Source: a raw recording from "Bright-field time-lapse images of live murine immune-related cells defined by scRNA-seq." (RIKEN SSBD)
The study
The depositors filmed single live mouse cells, then isolated each with an automated cell picker and assigned its type by single-cell RNA sequencing. One set covers three cell lines (T cell, leukemia, hematopoietic progenitor); the other covers primary blood CD4+ T, CD8+ T and B cells.

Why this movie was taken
It is one of many recordings in a collection that pairs label-free images with a sequencing-defined cell type, and it was not chosen for any event. It shows one cell assigned to the hematopoietic progenitor line, from the three-line set, apparently imaged as a mixture (inferred from the file name). No treatment or stimulus is recorded; medium, temperature and substrate are unknown. Greyscale bright field, 20x objective, one focal plane: brightness is optical contrast and depends on focus, not a reporter. 30 frames, 1 min apart, 0 to 29 min. The field is a 32 x 32 µm crop, enlarged 4x (0.08 µm per pixel as shown), with fixed contrast and no averaging. The crop appears to be re-centred on the cell in each frame (inferred), so travel cannot be measured and other objects may shift. Any other cell in view is of unknown type.

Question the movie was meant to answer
What do the shape, outline and internal texture of this cell look like in bright field, and do they change over 29 min?

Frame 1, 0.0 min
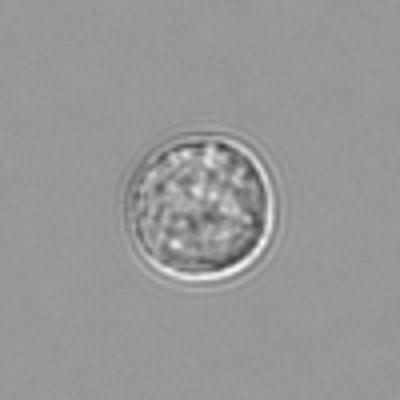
A hematopoietic progenitor normally lives in suspension or loosely held in marrow, and it stays round because an actomyosin cortex under the plasma membrane carries tension that balances the internal osmotic pressure. Such cells are known from other work to pack a large nucleus into a modest rim of cytoplasm filled with ribosomes, mitochondria and vesicles. They can break symmetry by blebbing, extending protrusions or rounding for division. With no stimulus recorded, this movie probes only what the cell does on its own over 29 minutes, read from outline and texture, with identity supplied by sequencing.

At the start the cell is at rest mechanically: it is nearly circular, about 11 to 12 µm across, with no bleb, uropod or lamellipodium, as expected if cortical tension is even and adhesion is weak. The smooth, continuous edge and strong refractive contrast with the medium suggest an intact membrane, though this is not a viability test. Its interior is densely granular, with small refractile spots that are probably vesicles, lipid droplets or mitochondria. I cannot trace a nuclear border or see a metaphase plate, so roundness alone does not indicate mitosis. The brighter rim on one side is probably optical rather than cell polarity.

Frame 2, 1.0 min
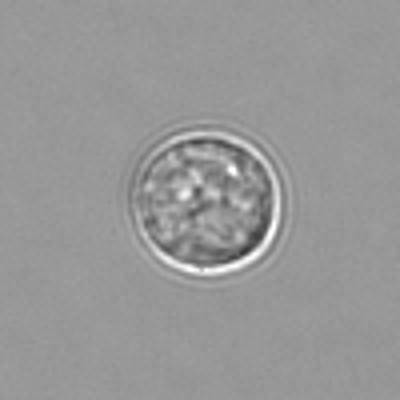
The progenitor's cortex keeps its shape while the contents seen in focus rearrange. The outline stays nearly circular at about the same 11 to 12 µm, with no bleb or protrusion, so cortical tension and cell volume look balanced over this minute.

Inside, the granule pattern is almost entirely replaced: the bright spots of the first frame cannot be matched one to one, and two strong refractile spots now stand out, one near the centre and one closer to the cortex. Vesicles and mitochondria can move several micrometres in a minute on motors or be jostled by cytoplasmic activity, which is one explanation. A weakly attached round cell could also roll, bringing another side of its cytoplasm into the focal plane. The rim is now brighter around more of the edge and the texture somewhat coarser, so a small focus change probably contributes as well. One-minute sampling cannot separate these, so I would not call this directed transport.

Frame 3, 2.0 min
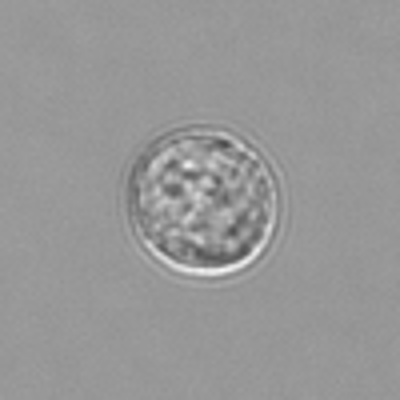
The progenitor keeps its spherical form for a second minute while the contents in view turn over again. Its diameter is still about 11 to 12 µm and no bleb or protrusion has formed, so there is no sign of swelling or of a local loss of cortical tension. The edge looks slightly straighter along one short arc, but this is too small to call a shape change.

Neither of the two strong refractile spots can be followed. The cytoplasm now shows a finer mottle of small bright and dark patches, probably organelles and vesicles at different depths. Such complete replacement across the cell, twice in succession, fits rolling of the whole cell or a shift in focal plane more easily than transport of individual organelles, though active stirring could contribute. The rim has dimmed over much of the edge, which supports a focus or tilt change rather than cortical remodelling. There is still no visible nuclear border or mitotic figure.

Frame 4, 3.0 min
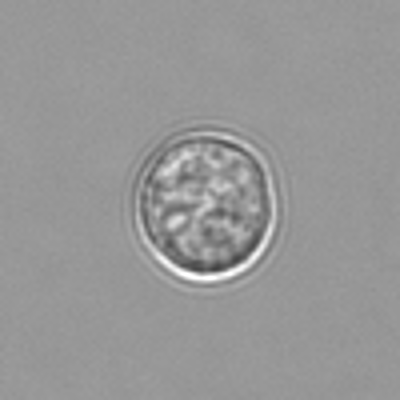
The progenitor departs slightly from a sphere: it is now about 6% longer than wide, still 11 to 12 µm across, with one flank flattened and meeting the rest of the edge at a shallow corner. A small local difference in cortical actomyosin tension could do this. So could a not-quite-spherical cell turning to show another profile, and the change is small enough that it needs to persist before it counts as a shape change. The membrane outline stays continuous, with no bleb or protrusion.

The contents in focus are replaced again. An oval refractile body about 1.5 µm long now lies toward one side of the cytoplasm, probably a vacuole, lipid droplet or cluster of organelles. It has no clear counterpart a minute earlier, so it more likely came into the focal plane than formed. The rim has brightened around nearly the whole edge, so focus has probably shifted too; rolling remains possible.

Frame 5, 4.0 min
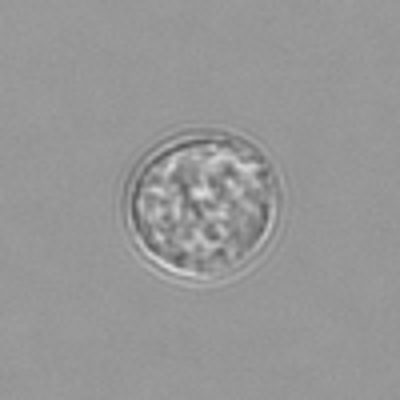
The progenitor loses last minute's flattened flank and is again almost circular, about 12 µm across, so that asymmetry was transient or belonged to a profile that has turned out of view. It does not mark the start of stable polarization.

A new irregularity lies along one shoulder: over roughly 4 µm the sharp dark edge gives way to a faint, paler margin, with a bright band separating it from the granular cytoplasm. A shallow bleb or thin, organelle-poor ruffle, where membrane lifts over a locally weakened cortex or actin pushes it out, could look like this. However, it barely projects beyond the round outline, and edge contrast has dropped elsewhere too, so tilt or defocus may explain it. I would wait for it to grow or persist.

The oval refractile body is gone and the whole granule pattern has turned over again, which still fits rolling or a focal shift better than dissolution of one organelle.

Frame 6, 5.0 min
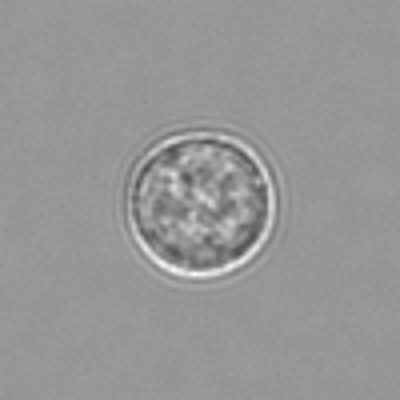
The progenitor is again evenly round, about 11 to 12 µm across, and the pale margin on its shoulder has gone: a smooth, unbroken edge now runs through that region. If that margin was a shallow bleb, the cortex has rebuilt beneath it and pulled it in; in other cells, blebs expand within seconds and retract over about a minute, so one could come and go between these frames. The rim has brightened around the whole circumference at the same time, however, so a return to a more level or different focal plane explains the change at least as well. Either way, the cell did not build a lasting protrusion there.

The cytoplasm has a softer, lower-contrast mottle, and last minute's bright patches near the shoulder and center cannot be matched. With outline and size steady, this still fits a changed optical section or rolling better than organelle loss. No nuclear border or mitotic figure is visible.

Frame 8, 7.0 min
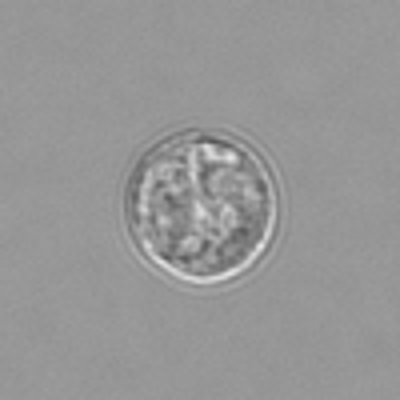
The progenitor may be lifting a thin, organelle-poor margin from part of its cortex again. Its rim had begun to break up along one shoulder at 6 min. By 7 min a pale band about 1 µm wide spans that shoulder and the adjoining flank, ending in a small step at the cell's top edge. A broad, shallow bleb or an actin-driven ruffle would exclude granules in this way. Recurrence of a margin like the one at 4 min makes a surface feature somewhat more plausible, but the rim has also thinned on the opposite flank, so tilt or defocus still contributes. The cell is still about 12 µm across, at most slightly elongated.

A narrow refractile streak, 3 to 4 µm long, now runs inward from near the step, beside a bright patch. It could be a membrane fold, a cleft between organelles or a nuclear indentation. The outline is not pinched, so nothing supports cytokinesis. The rest of the granule pattern has turned over again.

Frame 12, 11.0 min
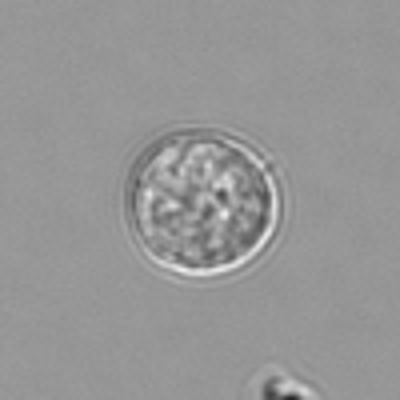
The progenitor's surface is active: at 9 min it pushes out a low, blunt peak, about 4 µm wide at the base and under 1 µm high, at its top edge, with flattened flanks on either side. The peak is gone by 10 min. Because the outline itself bulges while the rim stays sharp, this is stronger evidence for a real protrusion than the earlier pale margins. The granules support that: from 9 to 10 min much of their pattern, including a bright granule near the center, stays in place, so the cell hardly turned and rolling is unlikely to have hidden the peak. A small bleb or a brief actin-driven push could produce it, and its disappearance probably reflects retraction by cortical contraction.

A thin spike about 1.5 µm long crosses the opposite margin only at 8 min; it may be a filopodium, a membrane tether or debris.

By 11 min the cell is slightly wider than tall, about 12 µm across, with one straightened shoulder and a granule-poor crescent along the other. No lasting polarity has formed. The streak at 7 min was gone a minute later, so it was not a stable cleft. Granule turnover is therefore not constant: it was complete from 7 to 8 min but paused from 9 to 10 min.

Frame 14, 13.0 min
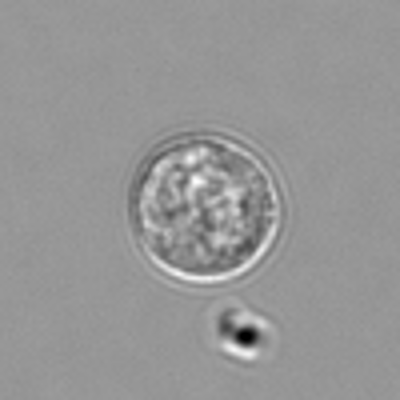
The progenitor keeps its rounded, roughly 12 µm body while it and a small neighbouring object draw together. The gap closes slowly from 11 to 12 min, by less than 2 µm, then by about 5 µm in the next minute, leaving some 2 µm between them. Because the view follows the cell, either could be moving. The object, about 4 µm across and probably debris or a cell fragment, keeps the same shape and orientation, as a particle stuck to the substrate would if the cell were moving past it. Over the slow minute part of the granule pattern survives, including a bright granule near the center; over the fast one it changes much more. That makes rolling of the cell a more plausible cause of the turnover, and there is no sign of crawling: no leading edge or uropod forms.

The cortex builds no new protrusion, and one shoulder stays mildly flattened. The granule-poor crescent on the other shoulder lasts through 13 min, longer than the earlier margins, but it lies opposite the brightest rim, so shading may contribute. Two refractile patches, probably organelle clusters, now stand out in the coarser cytoplasm. There is no contact or uptake.

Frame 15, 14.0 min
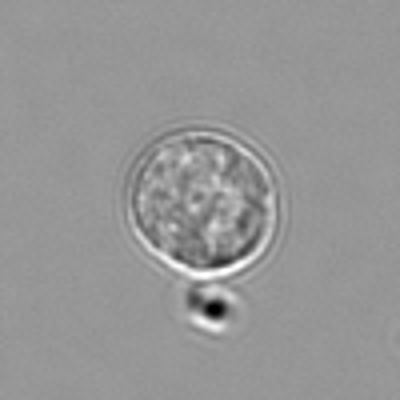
The progenitor and the small object come almost together, and the cortex facing it loses its even curve. A straight flank about 4 µm long now meets the neighbouring arc at a low, blunt corner beside the object, where the edge was smoothly round at 13 min. Locally uneven cortical tension, a slight push outward, or adhesion pulling on the membrane could each produce this. The similar peak at 9 min formed without the object this close, so contact need not be the cause, and a rolling, slightly irregular cell could also show such a corner.

The object shifts about 3 µm relative to the cell and again keeps its orientation, still consistent with a fixed particle and a moving cell. Their optical halos overlap, so touching cannot be confirmed; no cup of membrane surrounds the object, giving no sign of phagocytosis.

The granule-poor crescent has gone and a crisp rim runs there, favouring tilt or rolling over a stable cytoplasmic domain. The granules again cannot be matched.

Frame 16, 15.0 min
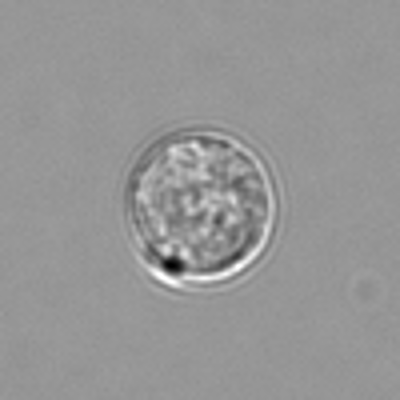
The progenitor moves onto the small object, most likely passing over or beneath it. The object's dense core has shifted about 4.5 µm relative to the cell and now overlaps the inner side of its margin. Its bright edge keeps roughly the same tilt and still projects slightly past the outline. A faint out-of-focus particle farther off shifts by a similar amount in the same direction, which supports a moving cell passing fixed objects. Drift or rolling is enough to explain this, since no leading edge or uropod forms.

Phagocytosis would also put the object within the outline, but no membrane cup preceded it, and one focal plane cannot distinguish inside from above or below.

The cortex is evenly round again at about 11 to 12 µm, so last minute's blunt corner was transient or rolled out of view. A granule-poor crescent has returned on the trailing shoulder, again opposite the brightest rim, so tilt or shading remains possible. The granules have turned over again.

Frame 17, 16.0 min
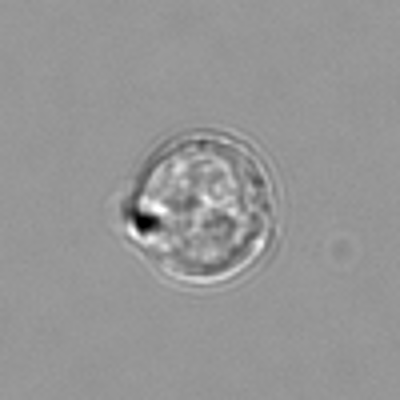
The progenitor keeps sliding or rolling past the small object, which now overlaps its flank. The object's dense core has shifted about 4 µm relative to the cell, and the distant faint particle by nearly the same distance and direction. That shared shift argues against the object being firmly bound to the cell or engulfed and carried along, although brief adhesion remains possible.

The outline is drawn into a blunt corner around the object, with a straightened flank beside it. The cortex may be indented or tugged by contact, but the object's own edge could also create part of this profile. No membrane cup, leading edge or uropod is visible.

Inside, a curved boundary now separates a rounded, mottled region from a paler crescent about 2 µm wide that holds a few dark granules. This is the best candidate yet for a nuclear border with cytoplasm beside it, perhaps brought into focus as the cell turned; it needs to persist. The earlier granule-poor crescent on the trailing shoulder has narrowed to a dark rim.

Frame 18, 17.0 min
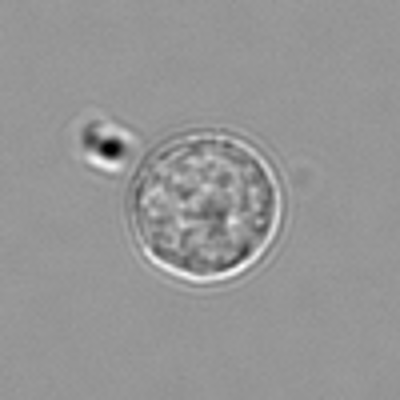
The progenitor parts from the small object, which now lies clear of the cortex by about 1 to 1.5 µm with its two-part shape and orientation unchanged. Passing over or alongside it therefore explains the overlap at 15 and 16 min, and lasting engulfment is ruled out. Relative to the cell, the object and the distant faint particle both shift about 6.5 µm in the same direction, strengthening the case that the cell moves past fixed objects. Without a leading edge or uropod, passive drift or rolling is more likely than crawling.

The cortex shows no lasting dent or tether where they overlapped, and the cell is again nearly round at about 12 µm. The blunt corner there was therefore temporary or partly the object's own outline. A slight straightening remains along the lower flank.

The curved internal boundary has not persisted; mixed granules fill the cell again, weakening its reading as a nuclear border, though rolling or refocusing could hide one.

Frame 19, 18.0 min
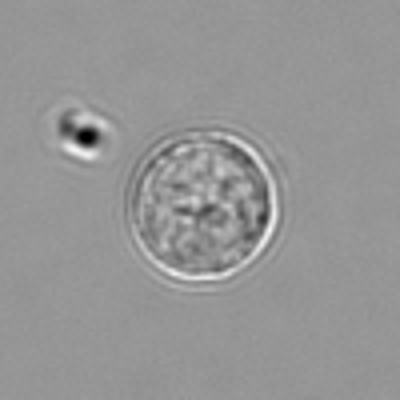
The progenitor keeps drifting or rolling away from the small object, but more slowly. The object shifts only about 2 µm relative to the cell, against 6.5 µm in the previous minute, and the gap widens to about 3 µm. Such uneven steps fit passive motion or intermittent weak adhesion, and there is still no leading edge or uropod. The distant faint particle is barely distinct; a similar shift would have brought it to the cell's margin.

The cortex is smooth where the object passed, and the straightened lower flank has rounded again, so contact left no visible scar. A faint angle on the opposite flank is too slight to call a protrusion.

Many granules have changed again, but a dark, broken band 3 to 4 µm long near the cell's center probably continues last minute's dark patch, turned slightly. The other slow step, from 11 to 12 min, also kept part of the pattern, whereas the faster steps between did not clearly do so. Turnover that follows travel fits rolling better than organelle transport, though two slow steps are few. The band is too irregular to identify as a metaphase plate.

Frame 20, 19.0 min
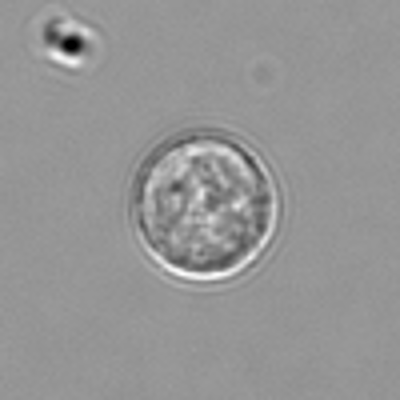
The progenitor speeds up again, and the gap to the small object widens from about 3 to 8–9 µm. The object shifts some 7.5 µm relative to the cell, against 2 µm in the previous minute, and keeps its orientation. A faint out-of-focus particle now lies clear of the cell's opposite shoulder. The same shift traced backward puts it at the cell's margin at 18 min, so the cell probably hid it and has moved past. The stop-and-go pace fits drift with brief weak adhesion, as no leading edge, uropod or trailing tether forms.

If the cell rolled without slipping, this step would turn it by roughly 75°, enough to replace most organelles in focus. The central dark band has indeed gone, although refocusing could do the same.

The cortex remains nearly circular at about 11 to 12 µm. A dark, granule-poor crescent returns on the trailing shoulder, again opposite the bright rim, so shading may explain it better than a bleb.

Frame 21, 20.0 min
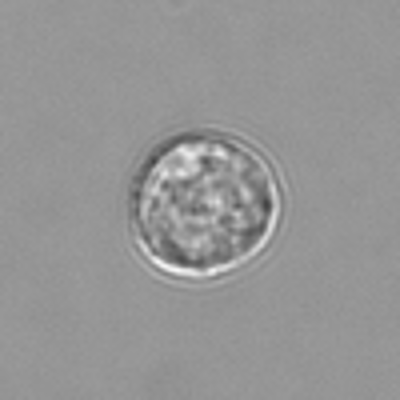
The progenitor keeps travelling, probably faster, and leaves the small object outside the view. A faint particle at the edge of the field is probably the out-of-focus one seen at 19 min. If so, it has shifted about 9 µm relative to the cell, still toward the trailing side but along a path swung about 40° from the previous step; an equal shift would carry the small object out of the frame. A changing heading of this kind fits drift more easily than steady directed migration. Rolling without slipping would then turn the cell by about 90°, consistent with another complete change of granules, including a new bright cluster under the trailing shoulder.

The dark, granule-poor crescent nevertheless stays on that trailing shoulder. A bleb or cytoplasmic domain fixed to a rolling cell should have turned away, so shading remains the better explanation, unless the cell is sliding.

The leading lower flank has straightened over about 5 µm, meeting the side at a blunt curve. Uneven cortical tension or a slightly irregular cell turning could produce this. No lamellipodium or uropod forms, so passive drift remains more likely than crawling.

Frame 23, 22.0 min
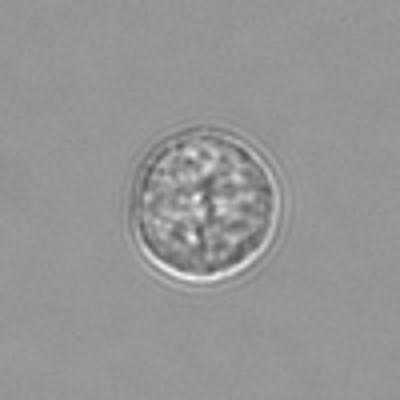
The progenitor deforms slightly, then rounds up again. At 21 min two opposite flanks straighten, the trailing shoulder and the leading lower side, leaving it oval by about 7 to 8%. By 22 min both have curved out again and the cell is about 12 µm across, at most slightly taller than wide. Uneven cortical tension that relaxes within a minute would do this, but so would an imperfect sphere turning.

The dark trailing crescent narrows at 21 min and is nearly gone at 22 min while the opposite bright rim remains. Fixed shading alone therefore cannot explain it; a change in tilt, focus or surface shape must contribute.

A broken dark band about 6 µm long now runs through the middle of the cell, flanked by refractile granules. It could be a nuclear fold or a gap between organelles. A metaphase plate would normally be straighter, with a clearer spindle zone beside it, and similar streaks earlier vanished, so it needs to persist.

The cell is still travelling. A faint, out-of-focus smudge, probably debris, shifts about 10 µm toward its trailing side from 20 to 21 min and has reached the edge of the field by 22 min. Rolling without slipping would turn the cell by nearly 100° in the first of those minutes, enough to bring the band into view from another side.

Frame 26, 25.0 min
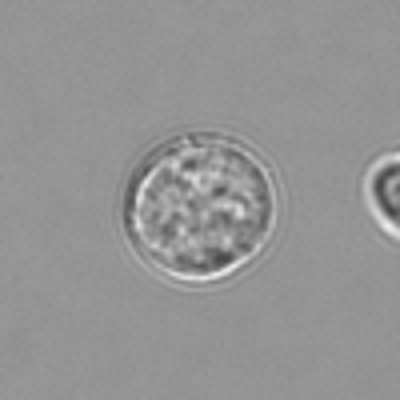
The progenitor's cortex briefly yields and recovers. At 24 min the cell is roughly 6 to 8% longer than wide, no more than at 21 min, then it is nearly round again at about 12 µm by 25 min, leaving one lower flank straightened. Uneven actomyosin tension or a slightly irregular cell turning could do this. No constriction forms.

A granule-poor crescent about 1 µm wide reappears on the shoulder at 23 min and lasts through 25 min. It gains a bright inner border and, at the end, stops at a small notch in the upper margin, much like the step at 7 min. That notch makes a shallow bleb or membrane fold more plausible than shading alone, although focus still contributes.

Neither the central dark band of 22 min nor the granules beside it can be followed with confidence to 23 min, where the pattern matches no better than in unrelated frames. By 24 min the band is clearly gone. It was therefore not a stable metaphase plate, and continued rolling or refocusing explains its loss better than a mitotic step.

A rounded neighbour of unknown type appears about 7 µm away at 25 min. Either could have moved, and they are not touching.

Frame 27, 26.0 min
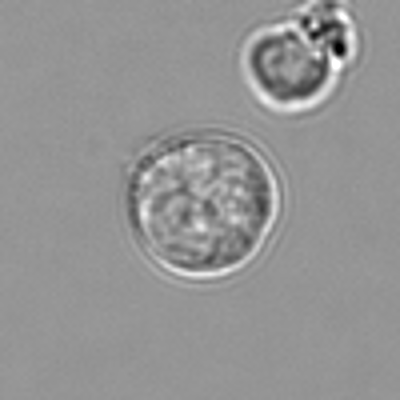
The progenitor probably drifts or rolls quickly past the neighbour that appeared a minute ago. If this is the same object, as its matching curved, slanted flank suggests, it has shifted about 14 µm relative to the cell, the largest step yet and in the direction earlier objects took. The gap has closed to 3–4 µm, without contact. The neighbour's rounded part is only 6–7 µm across and joins a dense, refractile cluster; it could be a shrunken, dying cell with fragments, but nothing here tests viability.

Rolling without slipping over that distance would turn the progenitor by roughly 130°, consistent with another full change of granules. The granule-poor crescent nevertheless stays on the trailing shoulder, narrower and patchier, and its notch has gone. That weakens my 25 min reading of a bleb or fold, unless the cell slides or the cortex renews it there.

The body remains about 12 µm across, with a blunt corner on the flank below the neighbour. No leading edge or uropod suggests crawling.

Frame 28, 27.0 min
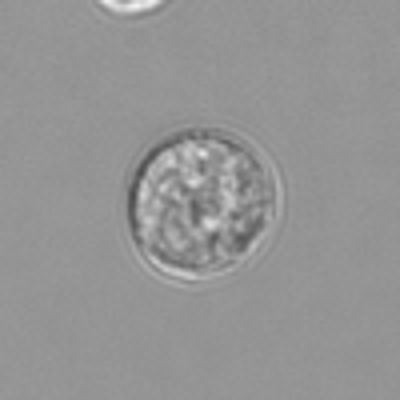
The progenitor keeps drifting fast, leaving the neighbour behind without having touched it in either frame. Relative to the cell, the neighbour shifts about 15 µm toward its trailing side, much like the previous minute, and the gap widens to about 10 µm with no tether. Two large steps in a row without a leading edge or uropod favour passive transport over crawling.

Rolling without slipping would turn the cell by nearly 150°, and most granules are indeed replaced. However, a bright granule just below the center sits almost where one did before; if it is the same organelle, the cell partly slid.

The outline is rounder at about 12 µm, and the blunt corner has gone. The progenitor's bright rim fades to less than half its strength around most of the edge, while the visible edge of the neighbour stays as bright as before. The whole field therefore probably did not lose focus; the progenitor itself may have lifted or tilted, or its margin may refract less. A pale, granule-poor band about 1 µm wide now lies inside the margin on the leading side, where the rim was crisp. It may be a shallow bleb or clear cortical cytoplasm, or the edge of a cell that has shifted in height. The dark trailing crescent persists, so shading or sliding remains likelier than a feature fixed to a rolling cell.

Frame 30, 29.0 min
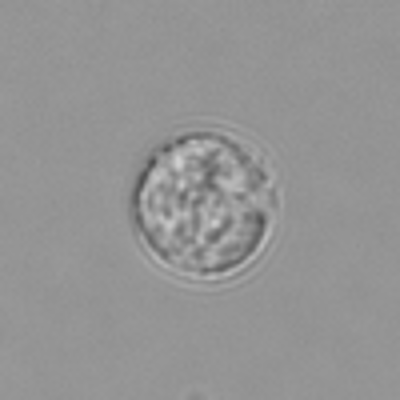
The progenitor's surface stays active to the end. At 28 min a faint, rounded outline reaches about 2 µm from the trailing shoulder and curves back toward the cell over about 3 µm. That closed, transparent shape fits a bleb better than a filopodium or tether, although a thin fold, or a transparent particle being passed, could look similar. It is gone by 29 min, through retraction, rolling or loss of focus.

On the opposite, leading flank, the pale margin seen at 27 min is still present at 28 min. By 29 min the dark border there is interrupted over about 3 µm, and granule-poor material bulges slightly through the gap. This localized break, with crisp border beside it, favours a shallow bleb over general defocus, but does not show that the membrane is ruptured.

The bright rim stays as weak as at 27 min and the texture is softer, so this is a lasting change rather than a flicker. The cell may sit at a different height, or its margin may refract less; viability was not tested.

A dark, rounded patch near the trailing margin at 28 min does not persist, and the granules turn over again. The neighbour has left the view, consistent with continued drift. The cell ends near 12 µm across, without stable polarity or division.

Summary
A hematopoietic progenitor in suspension stays round because tension in its actomyosin cortex balances internal pressure; this is known from other work and was not measured here. This cell kept a nearly circular body, 11 to 12 µm across, from 0 to 29 min, so its volume and average cortical tension probably changed little. Its cortex yielded only locally and briefly: a low peak at 9 min, blunt corners at 14 and 16 min, about 8% elongation at 21 and 24 min, a rounded, transparent outgrowth at 28 min that was probably a bleb, and a probable shallow bleb at 29 min. It formed no lasting polarity and did not divide.

From 11 to 20 min the cell shifted relative to a small object and a faint particle, overlapping the object at 15 to 16 min and leaving it behind by 17 min. A faint smudge was passed at 20 to 22 min and a neighbour at 25 to 27 min, in steps of about 10 to 15 µm. Without a leading edge or uropod, drift, sliding or rolling is likelier than crawling. The granules in focus turned over in most minutes but were partly kept from 9 to 10 min and in the two slowest measured steps, which points to rolling; focus changes and organelle movement may contribute.

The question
The movie answers this partly. The outline is answered well: the cell is round and smooth-edged at 0, 5 and 15 min, slightly flattened on its leading lower side at 20 min, and round with a locally interrupted border at 29 min. Its shape therefore changes little, and only transiently. Its bright rim, strong at first, is weak from 27 min to the end.

The texture is densely granular throughout, without a persistent nuclear border or a convincing metaphase plate. The pattern clearly changes, as all five frames show, but its cause is not proven: one focal plane and one-minute sampling cannot fully separate rolling, refocusing and organelle transport. A dark crescent recurs on the trailing shoulder, but it lies opposite a bright rim that mostly keeps the same direction through 26 min, so it is probably largely shading. One cell also cannot show whether any feature distinguishes progenitors from the other two lines.

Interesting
1. The dark border opens over about 3 µm at 29 min, and granule-poor material bulges slightly there, after the rim has faded for two minutes while a neighbour's edge stayed bright at 27 min. This could be a bleb forming where membrane detaches from the cortex, early membrane damage, or a cell that has lifted or tilted. Confidence is moderate for a local surface change and low for its cause. Imaging every second in focal stacks, with membrane and F-actin markers plus a viability dye, would separate these.

2. The cell passes fixed-looking objects in uneven steps, about 2 µm at 17 to 18 min but 7.5 µm in the next minute. Weak, intermittent adhesion could brake drift, but variable flow or stage motion could do the same. Relative motion is certain; adhesion is a guess. Uncropped movies with fixed beads, controlled flow and integrin blocking would test it.

3. The granule pattern partly survives when the cell hardly moves (about 2 µm at 11 to 12 and 17 to 18 min) and is mostly replaced when it travels 3 µm or more. Rolling predicts this; organelle transport does not require it. Confidence is moderate, because only two slow steps could be measured. Focal stacks every few seconds with a surface bead and labelled organelles would decide.

